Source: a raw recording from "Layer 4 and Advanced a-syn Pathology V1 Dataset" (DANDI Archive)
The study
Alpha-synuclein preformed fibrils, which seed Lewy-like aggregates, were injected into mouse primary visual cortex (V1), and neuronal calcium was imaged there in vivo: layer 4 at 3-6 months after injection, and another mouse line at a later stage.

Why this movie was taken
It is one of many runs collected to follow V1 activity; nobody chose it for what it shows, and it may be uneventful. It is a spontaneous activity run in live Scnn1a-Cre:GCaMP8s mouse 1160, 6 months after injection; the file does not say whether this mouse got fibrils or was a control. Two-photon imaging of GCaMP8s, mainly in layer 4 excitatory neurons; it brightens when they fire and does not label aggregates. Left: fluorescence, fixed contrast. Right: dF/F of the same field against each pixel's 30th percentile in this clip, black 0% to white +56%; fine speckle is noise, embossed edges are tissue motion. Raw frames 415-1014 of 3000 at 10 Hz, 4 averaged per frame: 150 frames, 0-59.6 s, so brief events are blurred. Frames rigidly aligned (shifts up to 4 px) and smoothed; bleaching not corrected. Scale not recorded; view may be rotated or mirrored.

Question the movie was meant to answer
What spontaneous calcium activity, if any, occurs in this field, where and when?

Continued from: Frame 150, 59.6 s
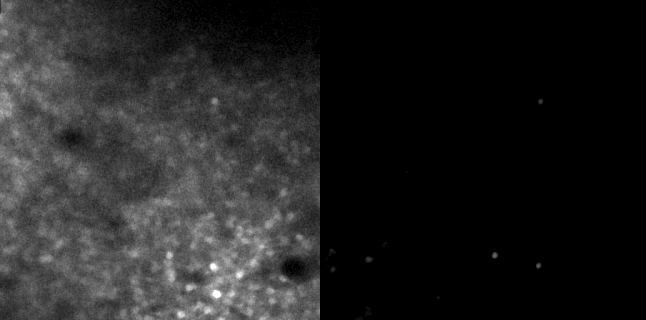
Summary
Layer 4 excitatory neurons receive visual thalamic input, amplify it recurrently under local inhibition and pass it mainly to layer 2/3. GCaMP8s reports their firing as calcium that rises during spikes and falls as it is cleared. Over this minute the network was neither silent nor globally synchronous: small, changing sets of neurons took turns, punctuated by broader bouts. Weak scattered activity at 0 s gave way to a loose bout near the smaller presumed vessel (1.6-3.6 s, up to about 13 clearly raised cells), then to strong single-cell firing at the bright cluster's edge (4.8 to about 12 s). The soma near the large vessel fired in several episodes (6.4-13.6 s and again near 16.4 s), while a separate neuron inside the bright cluster was active from 13.2 to about 17.6 s. About a dozen cells rose at 15.2-15.6 s, and the broadest recruitment followed at 19.2-21.2 s, peaking near 17 cells, several of them raised for seconds. Smaller bouts came around 26-28, 32-34, 37.6, 40-43 and 51-52 s, and a wider one of about 13 cells at 56 s. About half of detected cell episodes lasted 2 s or more, far beyond the roughly 0.2 s half-decay reported for jGCaMP8s in mouse cortex [PMC10060165], so repeated spikes are likely. At 59.6 s a few somata remained above baseline despite field-wide darkening.

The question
The movie answers this partly. Spontaneous activity clearly occurs: soma-sized rises appear across most of the field, but hardly at all in the dim margin, where dim signal limits detection. The clearest evidence is local brightening while the surroundings darken or stay dark, often in raw fluorescence too (4.8-8.0, 13.2-14.8, 29.6, 32.4-34.4, 37.6 and 56.0-59.6 s). Cells switch on together more than chance predicts: 14 onsets fell within 0.8 s at 19.2-19.6 s and 12 near 2 s, against about 8 for the busiest moment when each cell's trace is shifted randomly in time. Smaller near-shared onsets at 15.2-15.6, 37.2-37.6 and 55.6-56.0 s suggest common input less securely. The movie cannot settle spike counts, exact order, the source of drive or any effect of fibrils. Field-wide swings of up to about 16% between frames reach the presumed vessels and dim margin in similar proportion, fall as abruptly as they rise, unlike the cells, and leave the fine structure in place. They are probably mostly brightness changes rather than shifts of plane or network silencing, but a neuropil share cannot be excluded.

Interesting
1. Neurons recruited together stop at different times (15.6-16.0, 19.2-24, 32.4-35.6, 56.0-58.4 s). A brief common input may be prolonged differently by each cell's recurrent input or excitability. I am moderately sure of the pattern, not its cause. Test with faster imaging, motion-corrected traces, and pupil and running records.

2. Adjacent somata are sometimes active together (25.6-28.4, 37.6, 56.0 s). They could share inputs or belong to a local ensemble, but this is not established: nearby cells are more correlated than distant ones when only the field-wide signal is removed, and not when each cell's local surroundings are removed, so shared neuropil or out-of-focus light could explain it. Confidence is low. Repeat over all 3000 frames with calibrated neuropil subtraction, then map visual tuning and connectivity.

3. Some habitually bright somata still produce fresh rises (18.4, 32.4, 56.0 s), while others barely change. Brightness may therefore reflect indicator level or high resting calcium without excluding normal bursting. I am fairly sure of the rises, unsure why the cells are bright. Test with a calcium-insensitive reference fluorophore or lifetime imaging, then post-mortem staining for phosphorylated alpha-synuclein in matched cells, with known treatment and controls.

